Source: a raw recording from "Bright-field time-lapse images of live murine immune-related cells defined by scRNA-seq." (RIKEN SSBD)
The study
Single live mouse cells were filmed in bright field, then isolated by an automated cell picker and profiled by single-cell RNA sequencing, which assigned each cell its type. One set covers three cell lines (T cell, leukemia, hematopoietic progenitor); the other covers primary peripheral blood mononuclear cells (CD4+ T, CD8+ T and B cells).

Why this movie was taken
It is one of many single-cell recordings in the primary blood set, pairing a cell's appearance over time with its sequenced identity. This cell was typed as a CD4+ T cell. There is no fluorescent marker: grey levels are transmitted-light contrast in one focal plane and depend on focus. Nikon Ti2-E, 20x objective; 30 frames, 1 min apart, 0 to 29 min. The single panel is a 32 x 32 µm crop, enlarged 4x (bicubic) to 0.08 µm per pixel, so the enlargement adds no real detail; contrast is fixed and no frames were dropped or averaged. The crop appears to be re-centred on the cell in each frame (inferred), so travel across the dish cannot be read. No treatment, stimulus or control is recorded; medium, temperature and substrate are unknown.

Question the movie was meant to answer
No specific question is stated; what do this cell's outline, size and internal texture look like over 29 minutes, and do they change?

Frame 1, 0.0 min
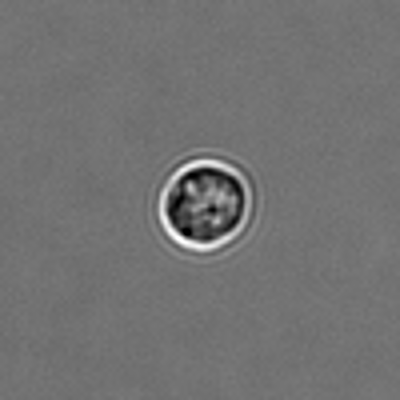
This CD4+ T cell is resting as a compact, unpolarised, nearly spherical cell. Its outline, about 7 µm across, is smoothly rounded apart from a slightly flattened lower-right flank, which leaves it a few percent longer one way than the other; there is no leading lamella, trailing uropod or bleb. That size fits a small, quiescent mouse lymphocyte, since activation roughly triples T-cell volume in other work (PMC10957176), but one frame cannot establish activation state.

In such cells the nucleus takes up about half of the volume (PMC10957176). If it is central, that leaves a shell of cytoplasm well under 1 µm thick, holding a few mitochondria, lysosomes and the centrosome. An actin cortex under the membrane, tethered by ERM proteins and tensed by myosin II, holds the cell round and supports short microvilli, which are too fine to resolve here. In other work, chemokine or integrin ligands break this symmetry within minutes, and T-cell receptor engagement makes the cell spread; no such cue is recorded here.

The patchy interior is probably mostly condensed chromatin, overlaid by organelles above and below the nucleus. A compact dark spot beside the membrane could be an organelle cluster or granule, though focus alone can set its darkness. The rim is unbroken, which suggests an intact membrane without proving viability; it is about half as bright on the right as on the left, so tilt or uneven illumination already shapes its look.

The recording asks whether this sequenced cell holds its outline, size and texture over 29 minutes or begins to polarise, swell or rearrange internally.

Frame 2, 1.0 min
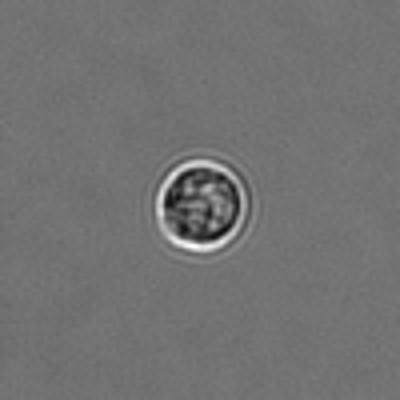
The T cell stays round and unpolarised while its interior is rearranged, or seen from a slightly different angle or depth, within one minute. Its diameter is essentially unchanged and it extends no lamella or bleb, so cortical tension still seems evenly balanced. The slight flattening along one flank has eased, a difference too small to call a shape response.

Inside, the dark spot beside the membrane has become weaker and more diffuse, and the compact central one now looks like a short curved band. Bright patches on opposite sides of the cell persist in roughly the same places, which argues against a large roll. A small tilt of a loosely attached cell, or organelles shifting in the thin cytoplasm over the nucleus, could produce this. So could a focus change, since contrast has softened throughout. The fading spot is therefore weak evidence for a discrete granule, and its loss should not be read as secretion.

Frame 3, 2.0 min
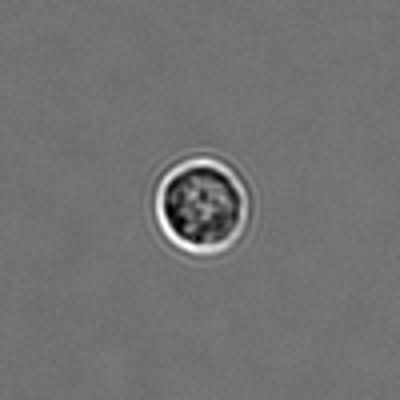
The T cell has probably rolled, bringing a different side of a largely unchanged interior into view. The curved bands seen at 1 min have given way to scattered spots, with a compact dark spot above the centre and dark patches gathered along one edge, and few features can be matched one to one. The rim is still sharp, so defocus alone is a less complete explanation, though a small focal shift could contribute. Thermal motion alone could turn a free sphere this size by tens of degrees per minute in watery medium, so neither motility nor active organelle transport is needed. The previous note's case against a large roll does not extend to this interval.

The cell remains unpolarised and nearly the same size. One flank is now slightly straighter and meets its neighbour at a blunt corner. This could be a small local imbalance in cortical tension or a slightly non-spherical cell seen from a new angle; it is not a lamella or bleb.

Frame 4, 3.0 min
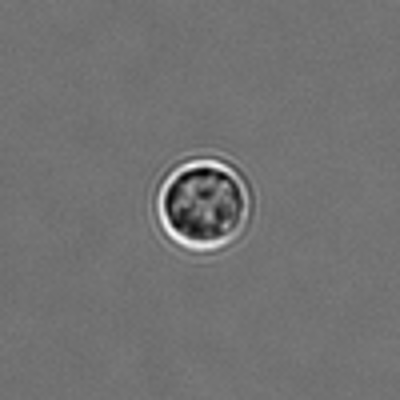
The T cell has returned to a nearly circular outline, so the straight flank and blunt corner at 2 min were transient. A brief local imbalance in cortical tension that has relaxed would explain this, as would a slightly non-spherical cell turning. Because the interior changed less than the outline might suggest, the frames do not decide between them. The diameter is a few percent smaller at most, within what focus could produce, so it is not evidence of volume loss.

Inside, the layout is partly preserved: the dark spot above the centre remains but is broader, and dark material still lies along the same lower edge. That continuity suggests a smaller tilt than in the previous minute, with some local organelle movement or focal change also possible. A small bright point has appeared beside the membrane; it could be a refractile organelle or vesicle entering the focal plane, and one frame cannot show that it is new. The cell is still unpolarised.

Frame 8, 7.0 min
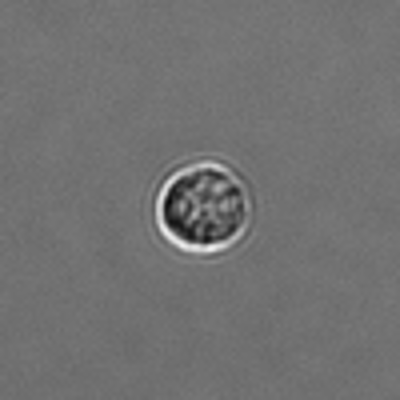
The T cell has become less evenly round, probably because its cortex is now unevenly tensed or anchored around the circumference. It was still nearly circular at 4 min, apart from a slight corner. By 5 min one lower flank had flattened, by 6 min two straighter flanks met at a blunt angle, and now flattened stretches flank a shallow bulge, leaving the cell about 5% wider than tall. Flattening therefore recurs and shifts position, so the relaxation at 3 min was only a pause.

The interior gives a partial guide to whether the cell is turning. From 3 to 4 min the dark spot above the centre and its bright neighbours turned together by about 15 degrees, and they could still be roughly followed to 5 min as the flank flattened, so local differences in myosin contraction or membrane-cortex attachment probably contributed there. From 5 to 7 min the pattern is lost, and a non-spherical cell turning is as likely.

The rim is faint on the bulging side, but that side has been dimmer than the left since the start, so the fading is weak evidence for a thin or sloping edge.

There is still no distinct bleb, lamella or uropod, so this is irregularity rather than established polarity.

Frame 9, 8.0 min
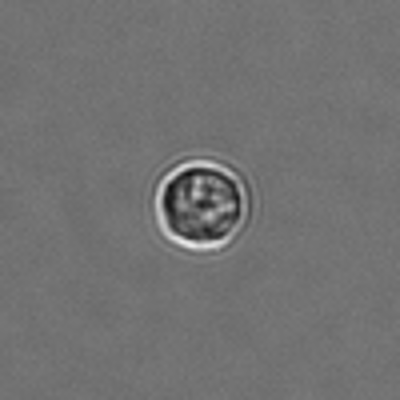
The T cell has drawn back its shallow bulge within a minute and is nearly round again, so the asymmetry at 7 min was a fluctuation rather than the start of polarisation. Cortical tension pulling a weakly supported patch back in would explain this, and so would a slightly non-spherical cell turning that patch out of profile.

Rounding is incomplete: short straight stretches and blunt corners remain along the lower edge. The formerly faint flank now has a more distinct rim, which fits either a retracted edge or one brought to a different focal height. The cell's apparent width is a few percent smaller, too little to show volume loss.

Inside, a dark bar now lies near the centre among bright patches, with few matches to the previous pattern. Turning probably contributes, but organelle movement and focus remain possible, so this bar cannot be called a new structure.

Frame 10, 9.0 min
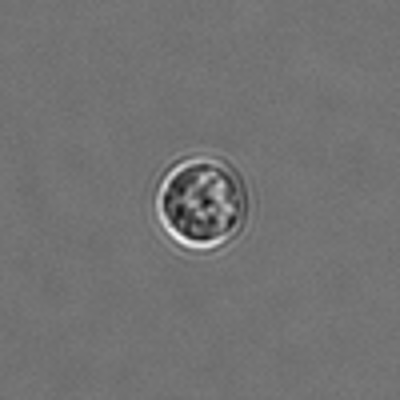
The T cell has smoothed most of its boundary but become uneven again along one flank, so low-amplitude shape fluctuation continues without a lasting axis. The straight stretches along the lower edge at 8 min have mostly given way to a smooth arc, while the right flank now has straighter sides meeting at a very blunt angle. Cortical tension evening out in one region as another yields would explain this, as would turning of a slightly irregular cell.

The rim on that flank has nearly vanished while the opposite side stays bright. The right side has been dimmer throughout, probably from tilt or uneven illumination, so only the extra fading this minute needs a cause in the cell; a thinner or sloping flank, a small tilt or a focal change would do. Fading alone does not show that the membrane has opened or a protrusion has formed.

Inside, the central dark bar is now a compact spot, and several separate dark spots lie near the edge. Turning or organelle movement could expose them, so they are not evidence of new granules. Overall diameter is within a few percent of before.

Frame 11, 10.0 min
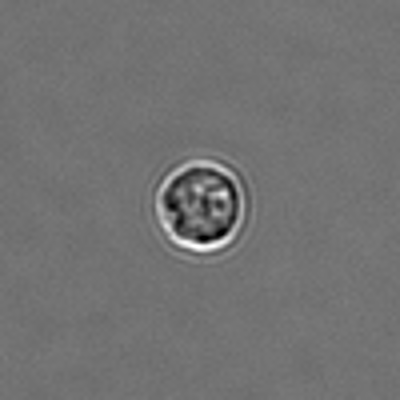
The T cell has evened out its right flank, so the blunt angle there at 9 min was another short-lived irregularity. That side is now a smooth arc with a distinct rim, as happened after the bulge at 7 min. Recovery within a minute fits a cortex under tension pulling a slack patch taut, although turning or a focal change could also restore the rim. The lower-left edge is now slightly uneven instead, with no bleb or lamella and almost no change in diameter.

Inside, dark material is more concentrated along the periphery and the centre is less speckled. On the lower-left side, a bright pocket separates the rim from the dark interior, making a notch. It could be a vesicle, a small cytoplasmic space beside an indented nucleus, or a shallow surface fold; bright field cannot separate these. Because the whole pattern changed together, a new viewing angle or focal depth probably contributes, so the peripheral darkening is not evidence of organelles moving outward.

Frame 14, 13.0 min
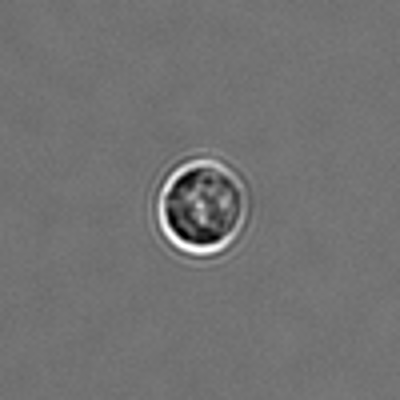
The T cell pushes out a shallow bulge that shifts and then subsides over three minutes. At 11 min it widens the left flank, making the cell about 7.8 by 6.9 µm; at 12 min it caps the upper-left to upper edge, roughly a quarter turn clockwise; by 13 min the upper edge stands out only slightly, beside a straighter upper-right side and a blunt right corner. At 11 and 12 min a paler zone separates the bulging membrane from the darker interior, suggesting that cytoplasm fills it while the nucleus stays on the other side. The bright notch at 10 min may have been an earlier view of such a space.

From 10 to 11 min much of the interior can still be followed with only a small anticlockwise turn, so the left bulge probably grew there and was not simply rolled into view. From 11 to 12 min the match is lost, so a lopsided cell turning could have carried the bulge upward; in other rounded cells bulges can also circulate as the cortex weakens ahead and re-forms behind. From 12 to 13 min a partial match suggests a clockwise turn of about 50 degrees, more than the bulge moved, so the two may not be locked together. One-minute sampling cannot show that it is the same bulge. No lasting front or uropod forms, and overall size is essentially unchanged.

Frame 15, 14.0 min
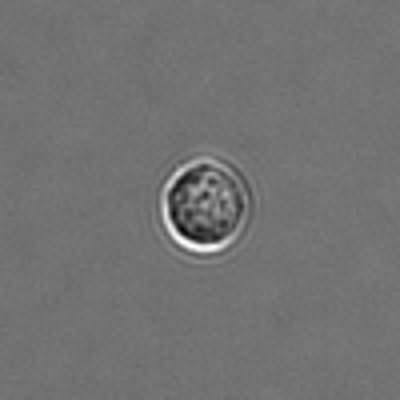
The T cell has drawn its upper edge into a blunt point, flanked by two straighter stretches of membrane, while its lower half stays a smooth arc. The point lies close to where the outline stood out farthest at 12 and 13 min, so one upper region has stayed prominent for three minutes and the earlier clockwise movement has not continued. A stretch of cortex that remains slack or weakly anchored would explain this, as would a fixed irregularity of the cell held at the top.

Part of the interior can be followed this time: the dark spot near the upper edge, the dark patch to its left and the pale area toward the right flank stay roughly in place, although the centre is poorly matched. A large roll is therefore less likely over this minute, and local yielding or contraction of the cortex more likely, though a small tilt could still bring a corner into profile. Dark material extends toward the point, without the paler zone seen beneath the earlier bulges.

Elsewhere the interior looks more finely spotted and its contrast is lower, which a focal shift could cause, so chromatin or organelles need not have rearranged. Size is essentially unchanged.

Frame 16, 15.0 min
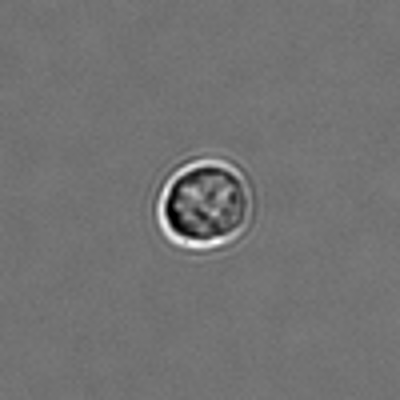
The T cell has drawn in or turned away the blunt point at its upper edge, and is now a slightly flattened oval. The upper edge is a smooth arc again, while the lower-right side has straightened and the lower-left end is fuller. Its longer dimension has changed from roughly top-to-bottom to roughly side-to-side with little change in projected area, so its shape changed without evident swelling or shrinkage. Cortical tension flattening the point as another stretch tightens would explain this. Rolling of a slightly irregular cell is at least as plausible here, because the spots that could be followed to 14 min are now mostly lost.

The interior shows broader patches, a dark bar below the centre and a thick dark crescent inside the left and upper edges. The crescent could be peripheral chromatin or cytoplasm seen from a new side, but a focal shift could also darken it, so it does not establish chromatin condensation. The cell still has no lasting front or uropod.

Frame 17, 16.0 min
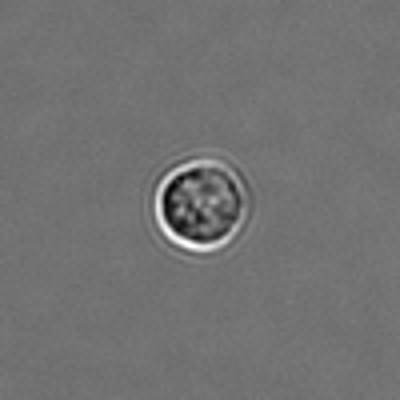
The T cell has rounded up from the flattened oval of 15 min, so that elongation was also brief and set no lasting axis. The lower-right side, straight a minute ago, is now an arc, while the upper-left and lower-left sides have become slightly straight. The projected area is about the same, and the cell has formed no bleb, lamella or uropod.

Inside, much of the pattern can be followed if the cell has turned clockwise by about 10-15 degrees: the dark bar below the centre has shifted toward the lower left, where it lies in a cluster of smaller spots. A turn that small in the plane of view cannot make an oval round, so real rounding by cortical tension is favoured over this minute, although a modest out-of-plane tilt could add to it.

The thick dark crescent has thinned and broken into patches along the left and upper-left edge, and dark material now also lines the right edge. Such quick reversal supports reading the crescent as a matter of viewing angle or focus, and argues against lasting chromatin condensation.

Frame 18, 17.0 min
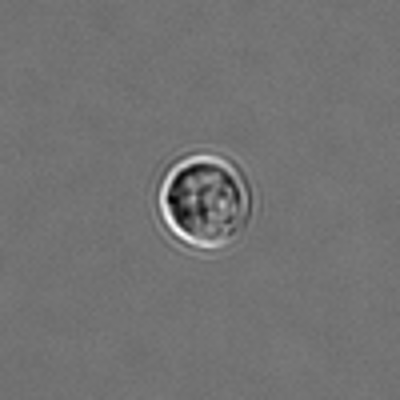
The T cell has become lopsided again, with a shallow bulge at its lower-right side that was a smooth arc at 16 min. The rim there has faded almost into the background while the opposite side stays bright. That side is the dimmer one in nearly every frame so far, but the lower-right rim has lost most of its remaining contrast this minute, so a thin or sloping edge or a tilt is probably added to the standing unevenness. The surrounding outline gives no sign of rupture or spilled contents.

Inside, dark material lies mainly along the upper and left sides, and the region beneath the bulge is paler with a few small dark spots. This may mark organelle-bearing cytoplasm on one side of an off-centre nucleus, with the cortex yielding outward over it. Away from the bulge, several patches can probably be followed from 16 min after a clockwise turn of about 30 degrees. A turn in the plane of view would not raise a bulge on a smooth arc, so local yielding is somewhat favoured, though tilting a fixed cytoplasmic pole into profile remains possible. Overall size is nearly unchanged, and no distinct bleb or lamella has formed.

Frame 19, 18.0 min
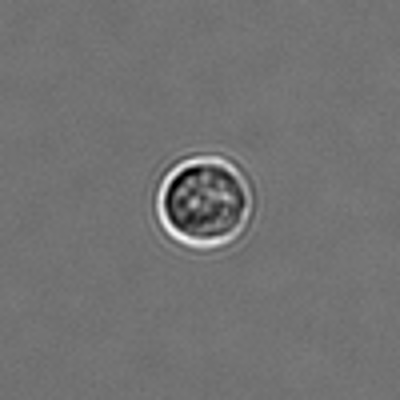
The T cell has lost its lower-right bulge within a minute and is nearly round again. The rim that had almost vanished there is continuous once more, which supports reading its fading as a thin, sloping or tilted edge and not as damage to the membrane. Cortical tension drawing a yielding patch back in would explain the recovery, as would the cytoplasmic pole turning out of profile. The upper-right side is now slightly straight and ends in a blunt corner at the right, so the irregularity has shifted and not disappeared.

The pale region beneath the bulge has also gone: dark material now lines most of the edge, thickest at the upper left, and surrounds scattered bright spots. Bulge, faint rim and pale interior disappearing together favours some turning, though cytoplasm flowing back as the patch retracted would look similar. The return of a dark crescent, like that at 15 min, again points to view or focus over chromatin condensation. Size is essentially unchanged.

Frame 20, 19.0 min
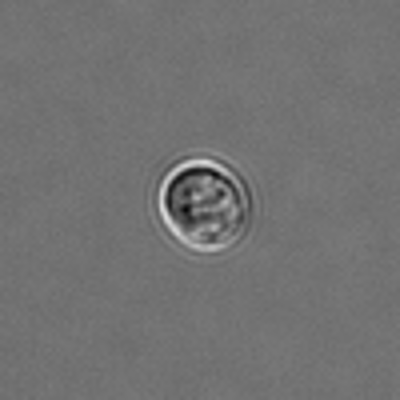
The T cell has become a short oval, about 7.7 by 6.8 µm, with a broad bulge at its lower-right end, while its lower-left and upper-right sides have straightened. Its projected area is within a few percent of before, so this is a change of shape or view without evident swelling.

The bulge, faint rim and pale interior seen at 17 min are back together on the same side, after being absent at 18 min. The dark crescent now runs along the upper edge and curves inward from the membrane on the right, leaving a paler strip outside it. This may trace the edge of an off-centre nucleus, with cytoplasm filling the bulge.

Much of the interior can be followed from 18 min after a clockwise turn of about 30 degrees; the dark spot at the left is then probably the patch that lay lower left, and not a new structure. Such a turn cannot by itself make a round outline oval, so a patch of cortex that yields, recovers and yields again is favoured over a cell simply rocking, though some tilt could still bring a cytoplasmic pole into profile. One oval frame does not establish polarity.

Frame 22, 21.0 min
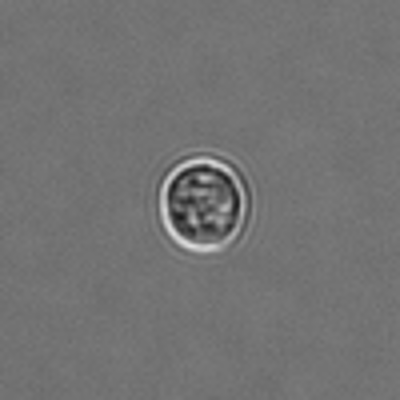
The T cell stays out of round for two more minutes, with its long axis turned from oblique to nearly top-to-bottom. At 20 min it is a tall oval of about 7.8 by 6.6 µm, more elongated than at 19 min, and by 21 min it has shortened only partly, to about 7.6 by 6.9 µm. This is the first elongation to outlast a single minute without rounding, but its axis has not kept one direction and no front or uropod marks either end. A large turn of an oval cell would explain the new axis, since the interior cannot be matched from 19 to 20 min; cortex tightening along the sides would too.

A smaller event comes and goes on top of this. At 20 min the lower-right bulge of 19 min is gone, while on the lower left the rim breaks step: a shallow notch adjoins a pale, low swelling outside a dark, ragged inner edge. By 21 min that side is a smooth arc. A small patch of membrane lifting from the cortex, or a fold being pulled taut, would fit, as would a fixed surface fold turning through profile. It is too small and brief to call a definite bleb.

The interior changes to short bars and patches with few sure matches, so turning probably continues. Projected area is about the same.

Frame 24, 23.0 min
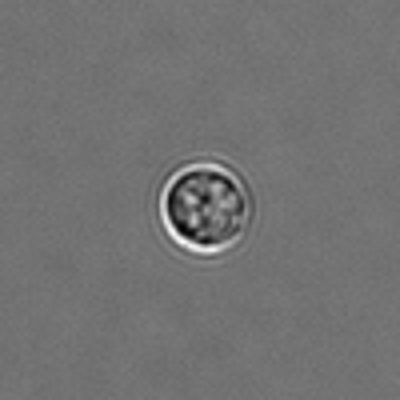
The T cell has flattened one side and largely rounded up again within two minutes, so its outline keeps changing without setting an axis. At 22 min its lower-left side was a long straight stretch ending in a blunt corner at the left, where the dark inner lining was missing and the interior pale. By 23 min that side is a nearly smooth arc again, lined by thick dark material.

From 21 to 22 min part of the interior can be followed with an anticlockwise turn of about 15-20 degrees, so a band of cortex contracting, and later relaxing, is a reasonable account of the flattening. From 22 to 23 min the match is lost, so rolling could have removed the flat side from profile.

The pale area at the left corner is gone by 23 min, and the paler interior lies at the lower right. The rim there is faint at 23 min with little bulging, but it was already as faint at 22 min and that side has been dim for most of the recording, so it does not show a cytoplasmic pole moving across the cell. Inside, a compact dark spot sits among bright patches near the centre. Projected area is about the same, and no bleb or uropod has formed.

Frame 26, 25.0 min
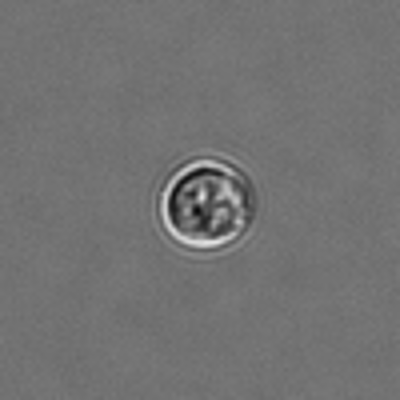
The T cell briefly evened out its surface, then yielded or turned a bulge into view along its right flank, so its shape still fluctuates without settling. At 24 min it was nearly circular, with the faint lower-right rim restored. The dark spot above the centre and the bright patches beside it could still be roughly followed from 23 min, so only a small tilt or local cortical tightening was needed over that minute.

By 25 min the right side is a broad, shallow bulge with a very faint rim, the upper edge comes to a blunt point, and most inner spots are lost, which favours a larger turn. A chain of bright patches lies just inside the bulge, probably organelle-bearing cytoplasm beside an off-centre nucleus.

The faint rim has repeatedly returned to this side. A cell loosely held in one orientation and rocking could do that, as could slightly uneven illumination. Projected area is nearly unchanged, and no distinct bleb or uropod has formed.

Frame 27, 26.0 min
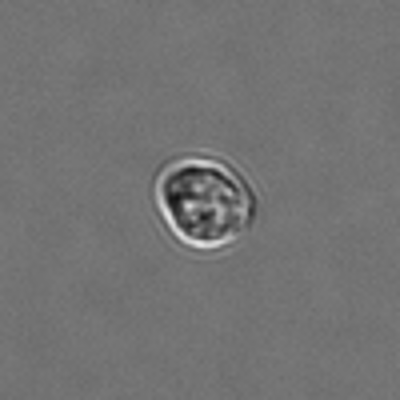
The T cell has become oval again, about 7.9 by 6.7 µm and the most elongated so far, with its lower-left and upper-right sides straightened and a blunt bulge at its right to lower-right end. Its projected area is about the same, so it has changed shape or viewing angle without evident swelling.

The outline resembles the 19 min oval: the long axis lies nearly the same way, and the dark crescent again leaves the membrane at the upper right, with a paler strip outside it. That strip is probably cytoplasm beside an off-centre nucleus. The inner patches do not match those at 19 min, however, so this is not clearly the same view of a lopsided cell rocking back; one weak patch of cortex yielding again, or a separate deformation, fits as well.

The rim nearly disappears only at the lower right, the side that is usually dim, while a dark edge still bounds the bulge higher up, so the membrane need not have opened. Most inner spots cannot be matched to 25 min, which suggests some turning. Earlier ovals lasted one to a few minutes, so this one does not yet show polarity.

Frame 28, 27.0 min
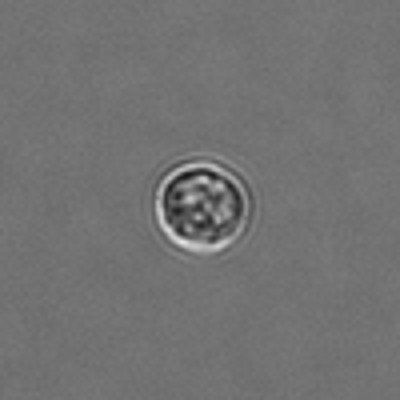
The T cell has rounded up within a minute, so the oval of 26 min set no lasting axis. Its lower-right bulge is gone, both straightened sides are arcs again, and the rim is continuous, so the earlier near-gap was not lasting membrane damage.

The cell has broadened across its former short dimension, from about 6.7 to 7.2 µm, as it shortened lengthwise from about 7.9 to 7.5 µm, keeping about the same projected area. An egg-shaped cell simply turned end-on should look smaller, so some real rounding by cortical tension is likely. A flattened or less regular cell could still turn into this view.

A bright patch left of centre may persist, but most spots cannot be matched with confidence, so some turning probably contributes. Dark material again lines the upper and right edges. Along the bottom that lining is interrupted, and the bright rim is broader with a slightly straight inner edge, perhaps a thin cytoplasmic margin or a tilt.

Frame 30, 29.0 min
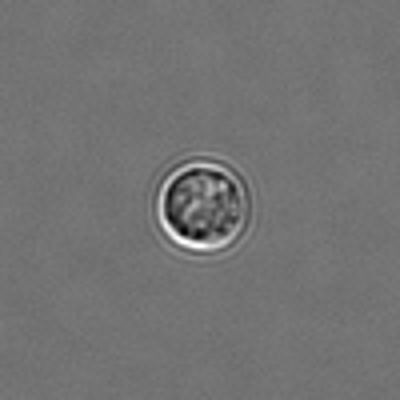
The T cell ends the recording nearly circular and unpolarised, slightly rounder than it began. At 28 min it was rounded but slightly taller than wide, with a subtly straight lower-left side, and by 29 min that side is a smooth arc. Cortical tension evening out would explain this, though a small turn could too. Its apparent diameter is about 3% smaller than at 27 min, within what focus could produce.

The rim is fainter on the right although no bulge is present, as it has been in nearly every frame since the start, so tilt or uneven illumination probably sets that difference and the faintness alone does not mark thin, yielding cytoplasm. Dark material now lines the left and lower-left edge, ending in two compact spots at the bottom, and most inner features cannot be matched, so turning or focus remains likely.

Over 29 minutes, the cell shows brief shape fluctuations and a changing interior, without sustained swelling, spreading or polarity. That fits a resting lymphocyte, but bright field alone cannot establish quiescence or fully separate cortical activity from rolling.

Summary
This CD4+ T cell behaves as a small, rounded lymphocyte that keeps its size and never polarises, while its outline fluctuates and its interior pattern changes from minute to minute. In such cells the nucleus takes up about half of the volume (PMC10957176), inside a thin shell of cytoplasm, and a tensed actin-myosin cortex keeps the surface round.

The cell began slightly flattened on one flank, about 7 µm across, and was nearly circular at 3-4 min. From 5 to 7 min it developed flats and a shallow bulge, then mostly rounded by 8 min. A bulge appeared on the left at 11 min and near the upper edge at 12 min, where the outline stayed slightly prominent at 13 min and formed a blunt point at 14 min; a flattened oval followed at 15 min. A lower-right bulge recurred at 17, 19 and 26 min. It rounded within a minute after 17 and 26 min, but after 19 min the cell became a tall oval at 20-21 min, with a small surface step at 20 min, and was nearly round only by 24 min. The cell ended nearly circular at 29 min.

In roughly a third of the intervals the interior could be followed, usually with a turn of 30 degrees or less; in the rest it could not. Several shape changes, at 10-11, 15-16 and 18-19 min, fell in followable intervals, so local cortical yielding and recovery probably contributed there. Rolling of a slightly irregular cell remains likely elsewhere.

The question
The movie answers the descriptive question partly. Outline: it changes slightly and reversibly, from nearly circular (3, 24 and 29 min) to ovals up to about 7.9 by 6.7 µm (26 min). No lasting front or uropod forms. Another CD4+ cell and a CD8+ cell in this set, filmed the same way, repeatedly elongated or put out processes, so such polarity would have been visible here. Size: apparent diameter stays at about 7.3 µm within a few percent, without sustained swelling or shrinkage. Texture: dark and bright patches are rearranged within one or two minutes, but one focal plane cannot separate organelle movement from turning or focus. The movie cannot establish activation state or viability, or show which features distinguish CD4+ T cells from other types.

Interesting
1. The cell repeatedly lost roundness and recovered, within about a minute at 15-16, 17-18 and 26-27 min and over about five minutes after 19 min. This could mean that resting cortex yields and re-tenses locally. Confidence is moderate for the shape changes, and low to moderate for the cause, resting mainly on intervals where the interior barely turned. Faster 3D imaging of membrane and F-actin, with and without myosin II inhibition, would separate this from rolling.

2. Bulges often coincided with a paler interior, and at 19 and 26 min a dark crescent left the membrane beside them. This could mark an off-centre nucleus with a cytoplasmic pole, a possible pre-existing asymmetry. Confidence is low, because the rim was dimmer on the right in nearly every frame, bulge or not, and the inner patches at 19 and 26 min did not match. Live nuclear, centrosome and mitochondrial labels, with the illumination direction changed, would test it.

3. The interior pattern changed faster than the cell's size or overall form, and was mostly unrecognisable after two minutes. Passive rolling is the simplest explanation, since thermal motion alone could turn a free sphere this size by tens of degrees per minute; active organelle movement is possible. Confidence in some turning is moderate. Tracking surface-bound beads alongside labelled organelles, in free and gently immobilised cells, would distinguish them.

